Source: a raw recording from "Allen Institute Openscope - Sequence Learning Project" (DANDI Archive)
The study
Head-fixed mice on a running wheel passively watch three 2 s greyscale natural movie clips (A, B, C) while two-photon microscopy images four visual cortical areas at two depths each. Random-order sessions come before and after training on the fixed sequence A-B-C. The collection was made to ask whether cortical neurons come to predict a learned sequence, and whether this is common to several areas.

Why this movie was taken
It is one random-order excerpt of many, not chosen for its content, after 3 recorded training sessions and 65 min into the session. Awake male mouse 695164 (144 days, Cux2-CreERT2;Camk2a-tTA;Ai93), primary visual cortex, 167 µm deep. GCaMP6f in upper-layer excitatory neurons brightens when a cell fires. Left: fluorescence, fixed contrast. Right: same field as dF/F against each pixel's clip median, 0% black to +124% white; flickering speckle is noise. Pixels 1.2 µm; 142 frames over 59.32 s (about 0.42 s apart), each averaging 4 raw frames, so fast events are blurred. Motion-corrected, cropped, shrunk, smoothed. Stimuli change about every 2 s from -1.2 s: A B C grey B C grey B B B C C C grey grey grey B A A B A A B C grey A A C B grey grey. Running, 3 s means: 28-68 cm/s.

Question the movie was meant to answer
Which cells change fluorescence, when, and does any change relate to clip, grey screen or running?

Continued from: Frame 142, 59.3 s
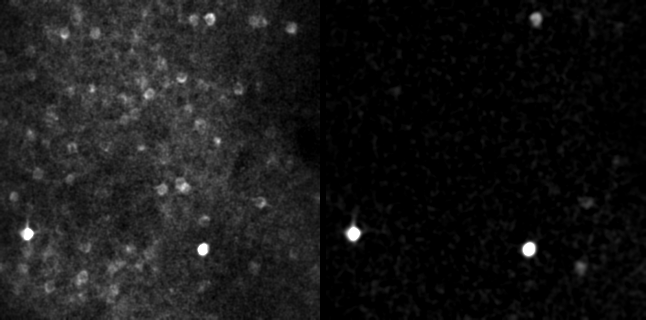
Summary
Layer 2/3 excitatory neurons relay firing through small, changing groups. Visual input probably selects cells, while recurrent excitation and unlabelled inhibition may shape group size and burst duration. In all nine B presentations, a left-hand ring rises at about 0.8 s, a bottom neuron peaks near 1.2 s (weakly at 1.7 s; 8.0, 13.9, 16.0, 18.1, 32.0, 37.9, 43.8-44.2 and 56.0 s), and an upper neuron bursts at the end, across the switch (2.9, 8.8, 14.7, 16.8, 18.9, 32.8, 38.7, 45.0 and 56.8 s). Clip C recruits a different group at about 0.6-1.1 s (3.8, 9.7, 19.8, 21.9, 23.6, 45.9, 53.4 s), then an upper-central neuron near 1.5 s (4.6, 10.5, 20.6, 22.3, 24.4, weakly 54.3 s). Clip A recruits few cells.

In grey, near silence (11.4-11.8, 25.7 s) usually gives way after more than a second to a few recurring cells, sometimes for seconds (26.5-31.1, 57.6-59.3 s). Strong bursts often light dendrites, which usually dim before the soma, as expected if thin processes clear calcium faster.

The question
Largely answered for clip and grey, not for running. Which cells change, and when, is clear to about 0.4 s. The B trio responds whether B follows A, B, C or grey, and a diffuse central soma responds in all seven Cs, after A, B or C. Such brief episodes, precise in time but variable in gain, are known for natural movies in mouse V1 (PMC8397750).

Grey has its own group: a top-edge neuron rises 1.2-2.0 s into all five grey periods, and left-hand, right-hand, lower and lower-right cells fire mainly in grey. Running cannot be isolated, because no 3 s mean falls below 28 cm/s. Faster stretches held fewer active cells, but A fell in the fastest ones, and the trend is not clear once clip is allowed for. The upper late-B neuron fires whether A, B, C or grey follows; late B content explains this, but a cell expecting C after B would look the same, so this excerpt cannot test learned prediction.

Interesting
1. A few neurons favour grey, with a delay (6.3-6.7, 12.2-13.0, 26.1-31.1, 48.4-48.8, 57.2-59.3 s). The recurrence is clear; its cause is a guess. Cells suppressed by contrast exist in mouse V1 (PMC6119723), but the delay fits a slower network or arousal change better. Blank screens of varied length, with pupil recording and still periods, would test it.

2. Clip A recruits few cells across three pairs (32.8-36.8, 38.8-42.8, 48.8-52.8 s): about 0.4 strongly active cells per frame, against 2.3 in B, 1.9 in C and 2.0 in grey. In a recording of this same field two days earlier, with the mouse still, A was again weakest; in one other mouse's V1 it was not. A's features may therefore suit few receptive fields here, though inhibition remains possible. Receptive-field mapping and interneuron recording would separate these.

3. Gain varies cell by cell. Across seven Cs the right-hand cell's peak ranges from under 10% to over 120% dF/F, while the diffuse cell stays between 31% and 52%. One shared gain cannot produce this, so cell-specific input or inhibition probably varies. Confidence is moderate, because 0.4 s sampling adds some scatter. Many repeats with faster imaging, compared against running and pupil size, would test it.

